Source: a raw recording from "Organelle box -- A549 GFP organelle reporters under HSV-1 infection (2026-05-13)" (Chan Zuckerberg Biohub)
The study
Live A549 human lung adenocarcinoma cells, each well carrying one of eight GFP-tagged organelle markers, are left uninfected or given mCherry-tagged herpes simplex virus 1 (HSV-1) at MOI 3 and imaged on a spinning-disk confocal.

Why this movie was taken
It is one of 16 infected fields (well B2) with the Golgi marker GOLGA2; 9 uninfected fields come from well A2. It was not chosen for what it shows. Four panels of one field: top left, GOLGA2-GFP (maximum projection, may not span the whole cell depth); top right, label-free phase reconstructed from brightfield, one plane; bottom left, viral mCherry, which fills infected cells, one plane; bottom right, Hoechst (DNA), one plane. Eight frames, every 3 h from 0 to 21 h after virus addition; 0.352 µm per pixel. Contrast is fixed, fluorescence is shown with gamma 0.7 and reduced in size, and the brightest parts can saturate. Bleaching, drift and focus are uncorrected. Cells can move, divide or detach unseen between frames; single planes miss material out of focus. Fields of one well may overlap and are not independent replicates.

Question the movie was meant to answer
Do the Golgi marker, cell shape, nuclei and viral mCherry signal change over 21 h after virus addition and, if so, when and in which cells?

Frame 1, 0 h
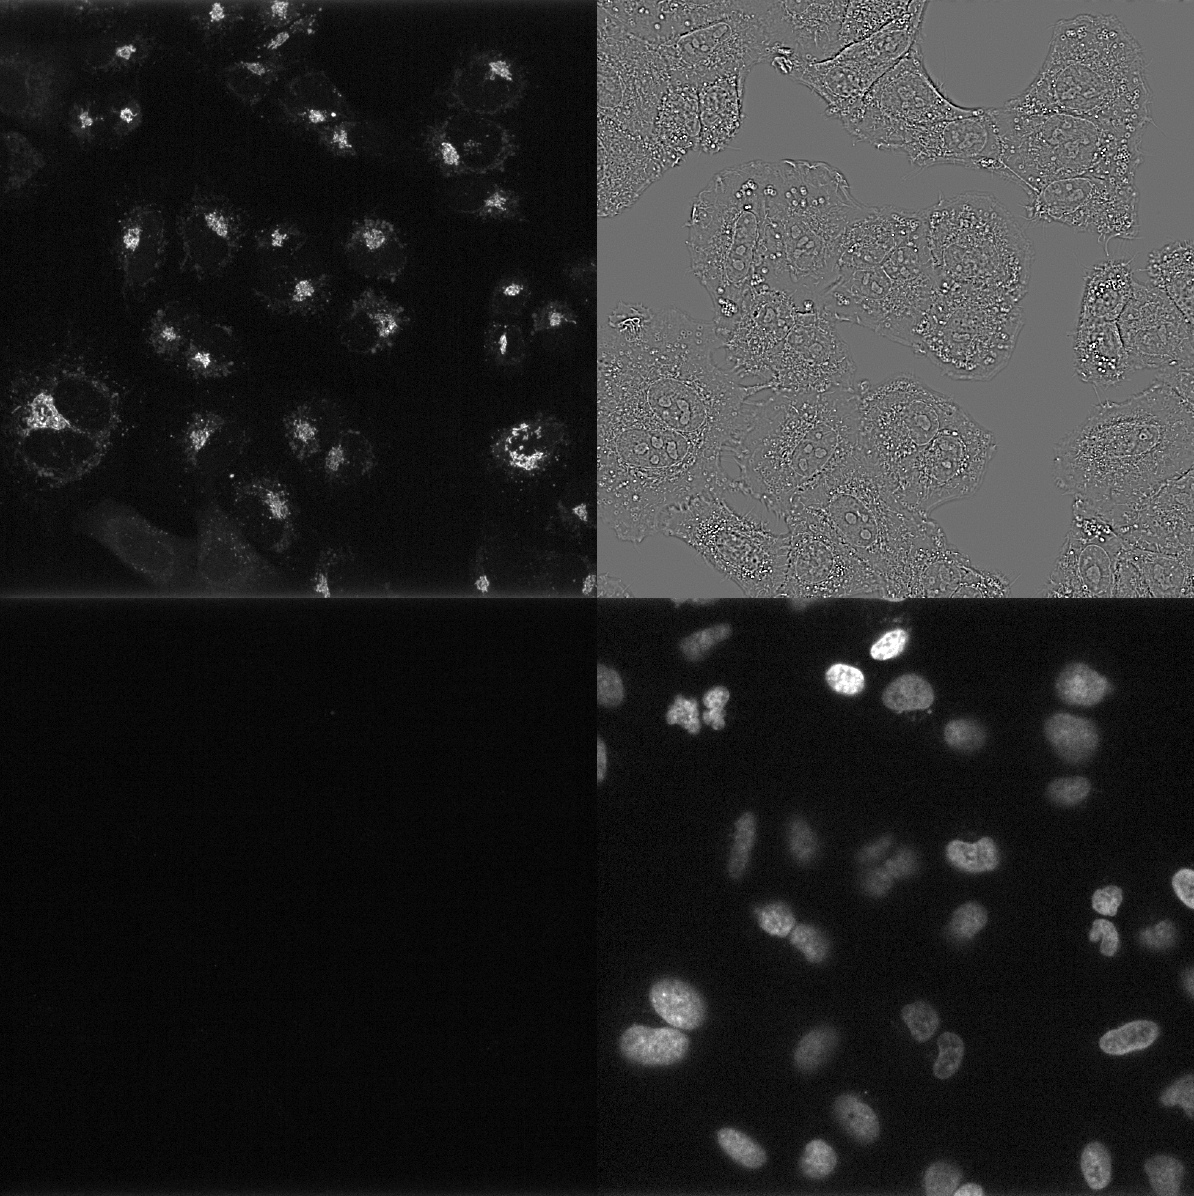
A549 cells, derived from lung epithelium, are meeting HSV-1 with their secretory pathway still in its resting layout. GOLGA2 (GM130) is a cis-Golgi matrix protein that helps tether vesicles arriving from the ER and link stacks into a ribbon, which dynein gathers near the centrosome. Most cells show this compact cluster beside the nucleus, with faint puncta around it that may be outlying Golgi elements or ER-to-Golgi carriers. Organization already varies: one large binucleate cell shares a single big Golgi between its nuclei, another cell has a looser, more open ribbon, and a few carry only weak, diffuse marker.

The cells are flat and well spread in contacting islands, with visible nucleoli. Hoechst fills mostly smooth oval nuclei; small, lobed, paired nuclei probably belong to daughters of recent divisions.

From other work, HSV-1 capsids travel along microtubules to the nucleus, where viral genes are expressed and DNA replicates; new particles later acquire envelopes from trans-Golgi and endosomal membranes, and the Golgi often fragments. The experiment asks when this takeover becomes visible. No cell yet shows mCherry above background, as expected before viral gene expression, so this frame cannot tell which cells virus has entered and serves as the field's baseline.

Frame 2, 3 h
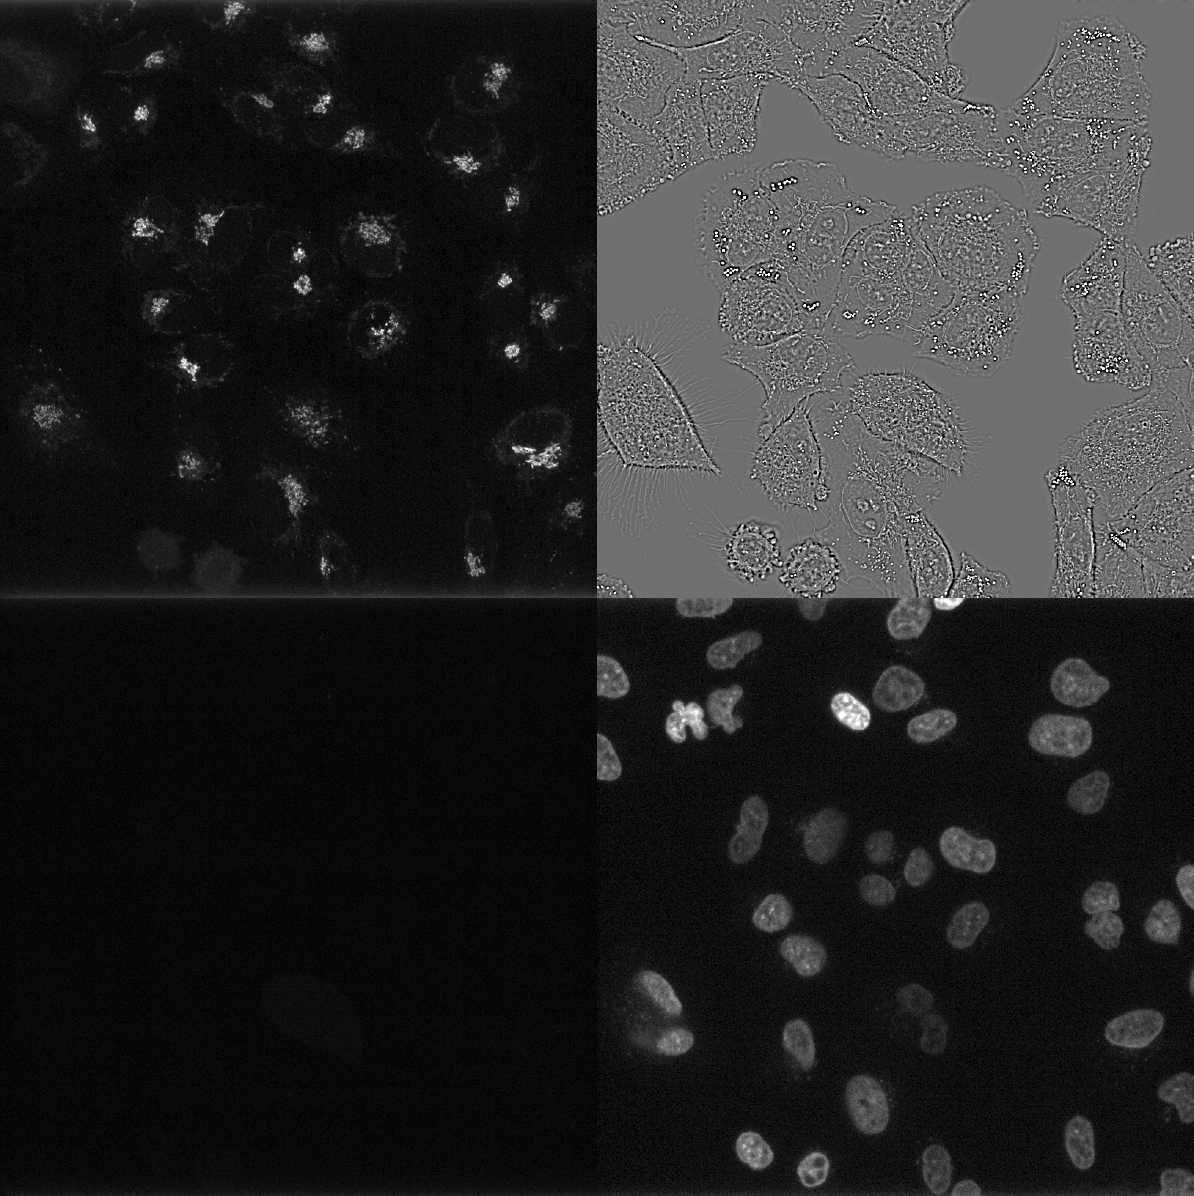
Some cells are losing their spread shape, and the first sign of viral gene expression appears. Faint mCherry now fills one cell with two nuclei, presumably because early viral expression has passed detection there. Its two neighbouring Golgi clusters have loosened into one patch of scattered GOLGA2 puncta, and its Hoechst is dimmer, though a shift in focus could contribute.

The large binucleate cell contracts sharply, leaving long retraction fibres where adhesions still hold. Its shared Golgi shrinks and dims, and its nuclei look smaller. Two cells with weak, diffuse marker have rounded up; intact nuclei without condensed chromosomes argue against mitosis, and one shows DNA concentrated at its rim. These two carry a trace of mCherry, well under half the rise in the first positive cell, which makes early infection the likelier reason for their rounding. The contracted cell has none above background, so infection before detectable reporter or unrelated stress could explain it.

Most other cells stay spread with compact juxtanuclear Golgi, and the open ribbon has gathered into a band beside its nucleus. Sharper nuclear texture across the field probably reflects focus.

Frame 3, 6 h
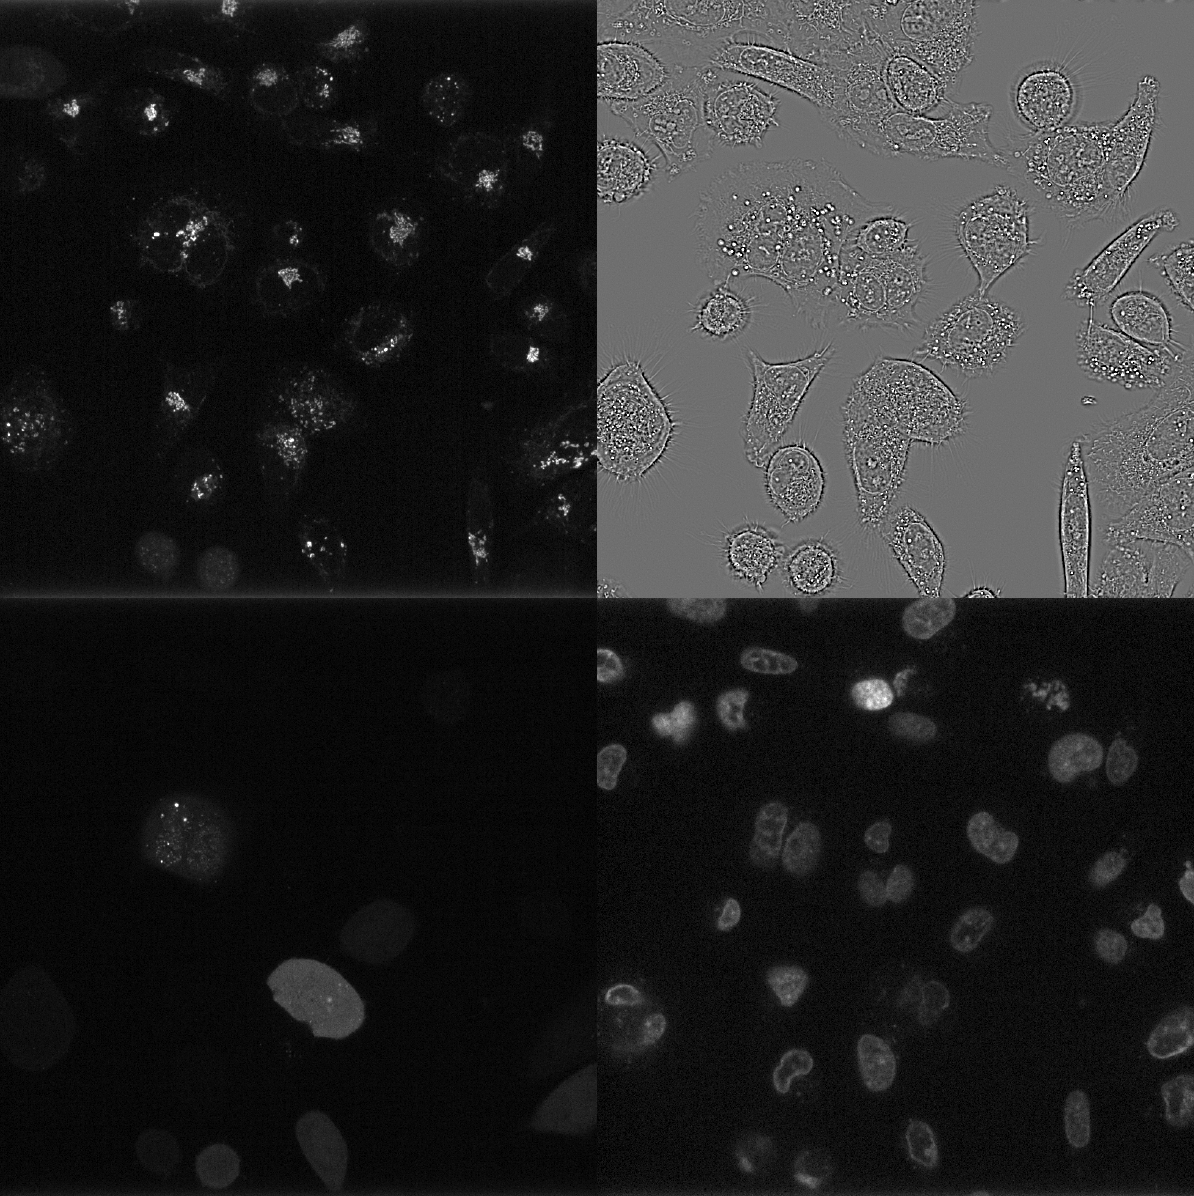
HSV-1 gene expression is now spreading through the field, and infected cells are reorganizing both Golgi and nucleus. mCherry has risen strongly in the first positive binucleate cell and appears more faintly in roughly eight others. They include the contracted binucleate cell and both rounded cells, so early infection now better explains their shape change at 3 h.

Golgi ribbons have broken up in several positive cells: the contracted cell's single cluster is now scattered puncta, and the former band is a wide spray of fragments. Many mCherry-negative cells keep compact Golgi, even where they too have narrowed or rounded as the islands come apart. Hoechst outlines the nuclear rim in several positive cells, probably because viral replication compartments push host chromatin outward.

Two central nuclei now lie together in one mCherry-positive area with bright puncta; fusion or crowding could explain this. A rounded, faintly positive cell holds clumped chromatin and dispersed Golgi puncta, which resembles early mitosis, though virus-induced condensation is possible.

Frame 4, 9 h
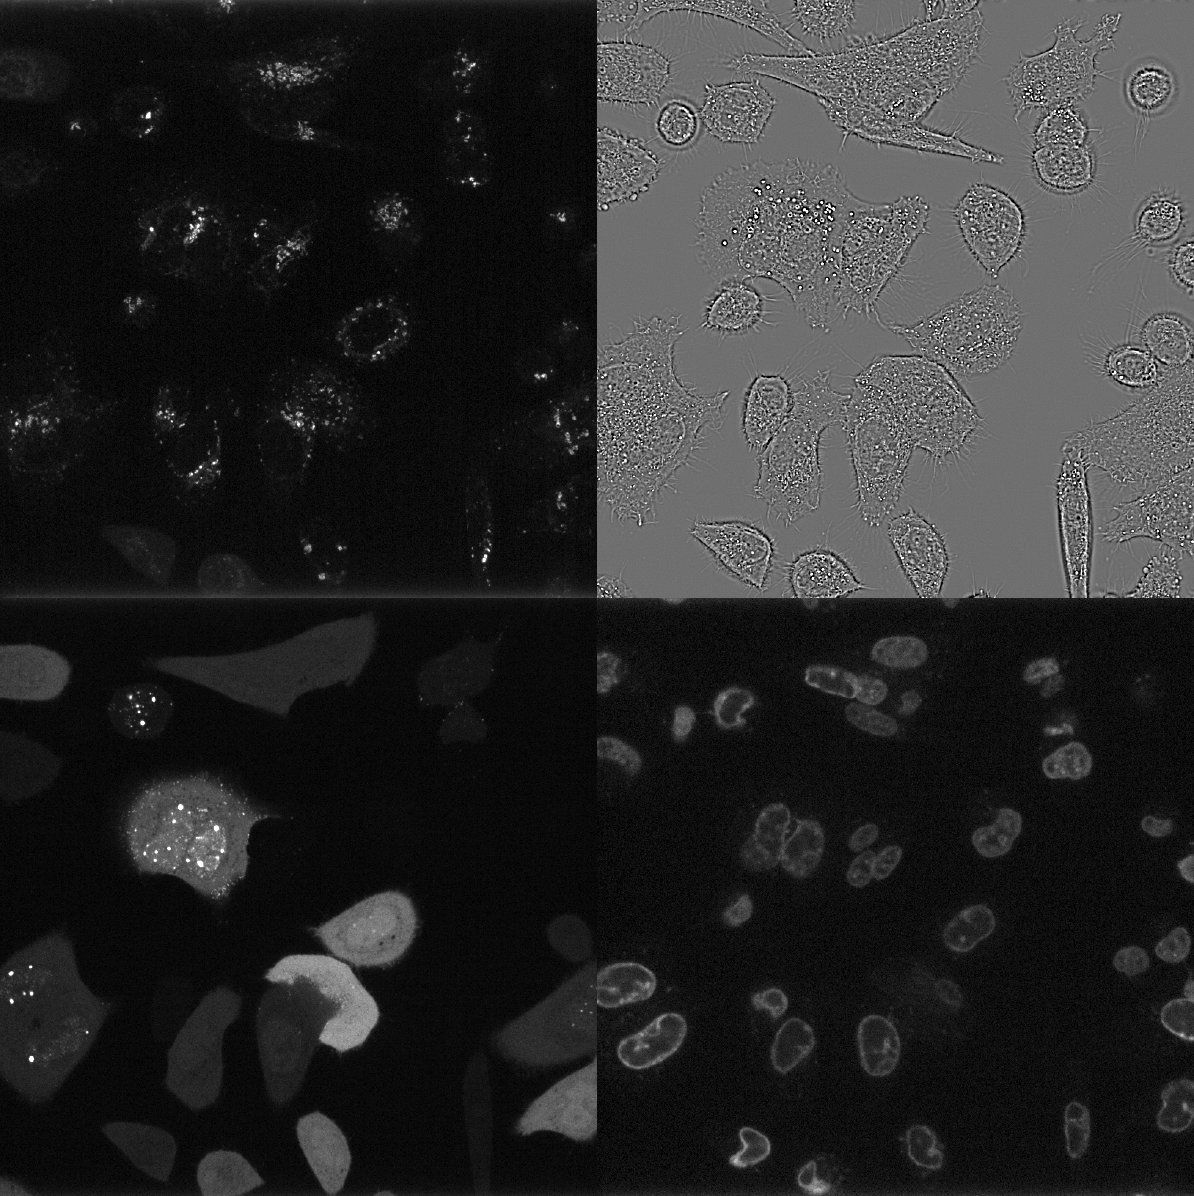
HSV-1 gene expression now occupies about twice as many cells, and infected nuclei are being remodelled. mCherry has brightened in earlier positives and appeared in others. Bright mCherry foci overlie nuclei in three cells; these may be viral protein assemblies, though the reporter's fusion partner is not stated. Hoechst has shifted to the rim of many positive nuclei, and the contracted binucleate cell's nuclei have enlarged, fitting expanding replication compartments. The first positive cell's DNA is now barely detectable, perhaps partly from focus.

That binucleate cell and the two rounded ones have spread again, so their early contraction was reversible, not terminal cytopathic rounding. In another positive cell, the Golgi band has become a ring of GOLGA2 fragments around the nucleus. Golgi loss lags elsewhere: the central binucleate cell keeps juxtanuclear clusters despite strong mCherry. Its mCherry stops at a negative neighbour, arguing against fusion between those two.

Two faintly positive cells now lie near the clumped-chromatin cell's former position, favouring mitosis, though the division itself was not captured.

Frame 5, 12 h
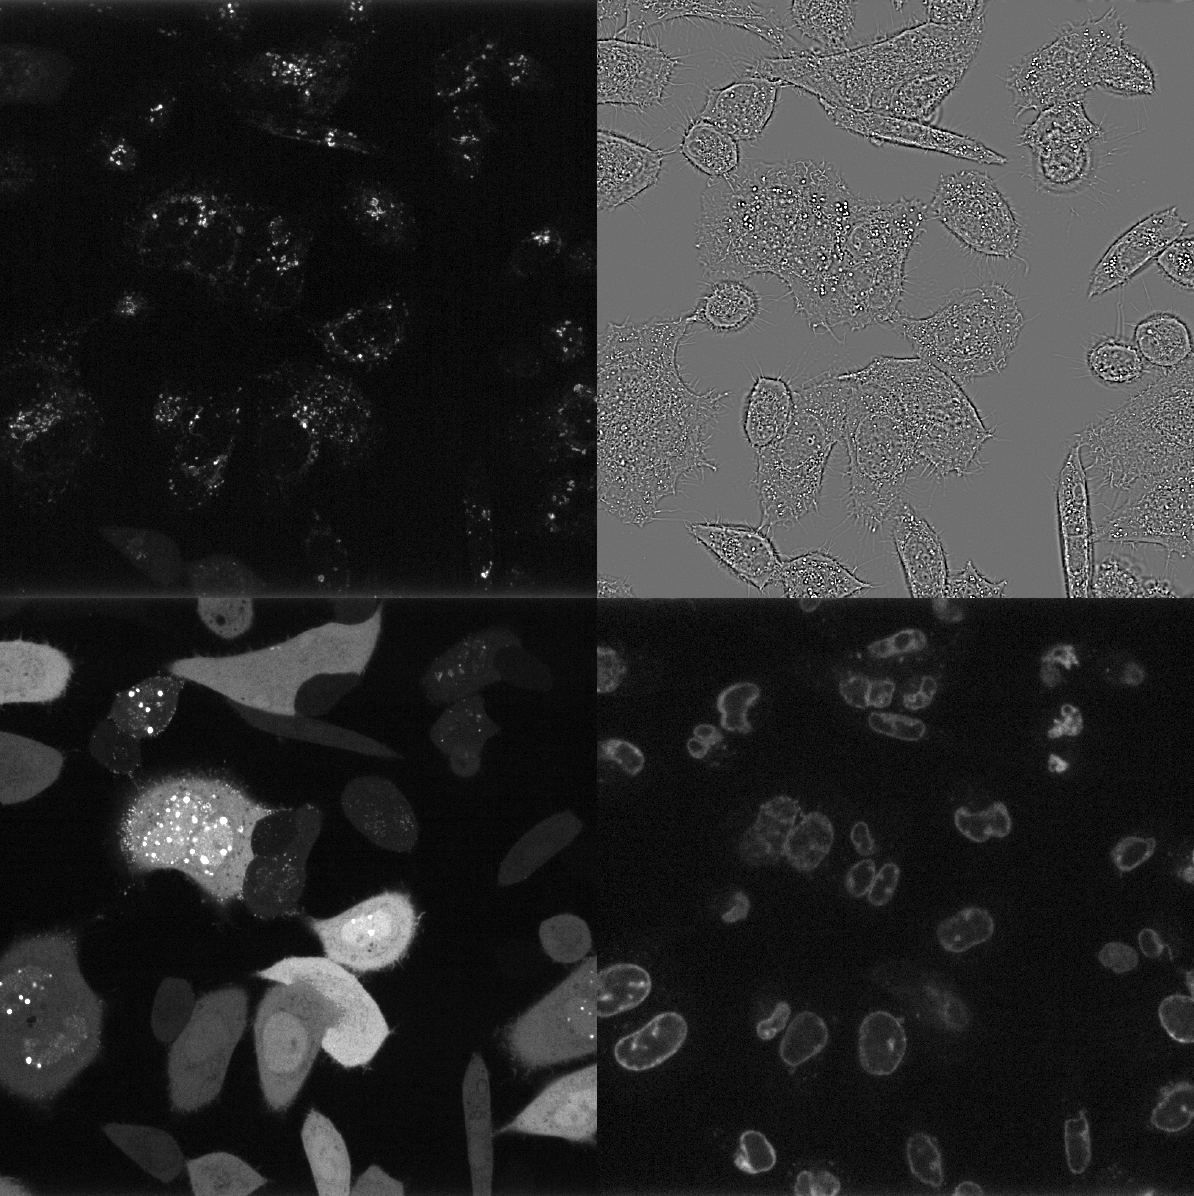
HSV-1 gene expression has now reached nearly every cell, at very different stages. The long upper cell and several earlier positives brighten, while neighbours that were negative at 9 h now carry faint mCherry. These late starters could be slow first-round infections or targets of new virus; the frames cannot tell. The central binucleate cell's mCherry still drops sharply at its newly positive neighbours, so their contents have not mixed, further arguing against fusion there.

That cell's bright foci have multiplied, and its juxtanuclear Golgi clusters have now broken into finer GOLGA2 puncta. The teardrop-shaped cell gains nuclear foci, and mCherry becomes nuclear-enriched in another, suggesting reporter accumulation where viral replication occurs. Hoechst rims persist, and some upper nuclei are strongly lobed or clumped.

Golgi loss still lags behind expression: a newly positive spindle cell keeps a compact cluster, as does a rounded mCherry-negative cell. Several formerly rounded cells have spread, so mCherry-positive cells remain adherent. The first positive cell's DNA is slightly clearer, favouring focus for part of its earlier dimming.

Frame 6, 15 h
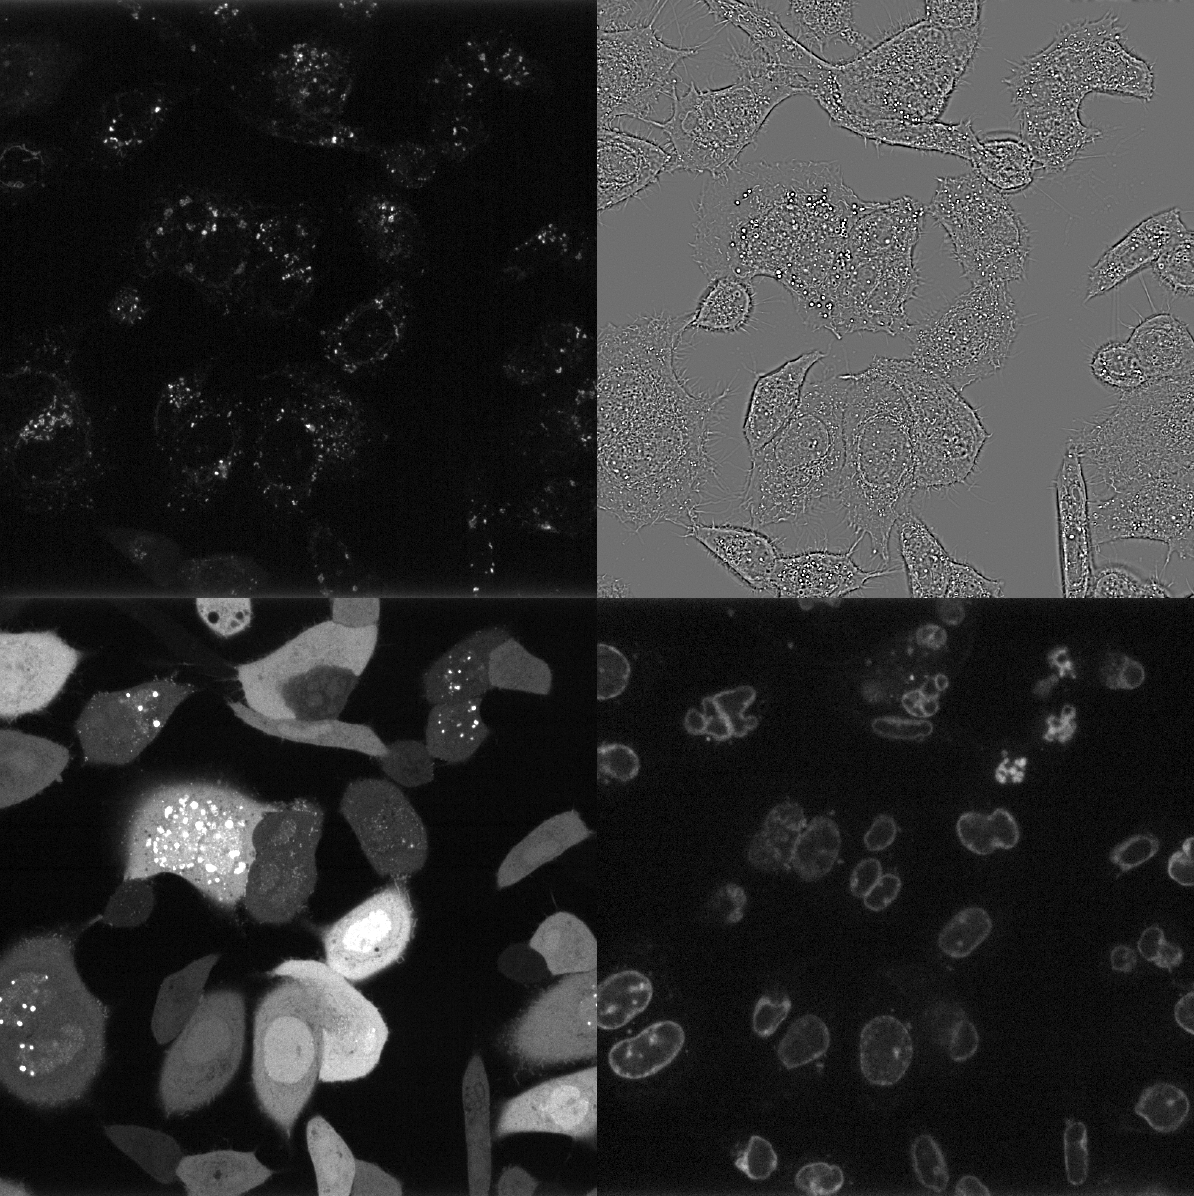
HSV-1 infection is now maturing within cells more than spreading between them. In the teardrop-shaped cell, separate nuclear mCherry foci give way to a saturated, nearly nucleus-wide signal, and its neighbour's nucleus brightens evenly. Tagged viral protein is probably accumulating where viral DNA replicates. The central binucleate cell instead gains larger, denser foci around and over its nuclei, so reporter distribution differs among cells.

The rounded cell still negative at 12 h now has faint mCherry, and its compact Golgi cluster has dimmed and loosened. Other late positives brighten.

Two other contacts now suggest fusion. Two small upper cells have become one spread area, with adjoining lobed nuclei and one Golgi patch; the border between the central cell's dim neighbours has also faded. Overlap or equalizing expression could explain both, while the central cell's own border stays sharp.

A small rounded cell beside the upper right group holds grape-like DNA clumps, suggesting nuclear fragmentation or extreme lobing. Most cells remain adherent, so widespread lysis is not evident.

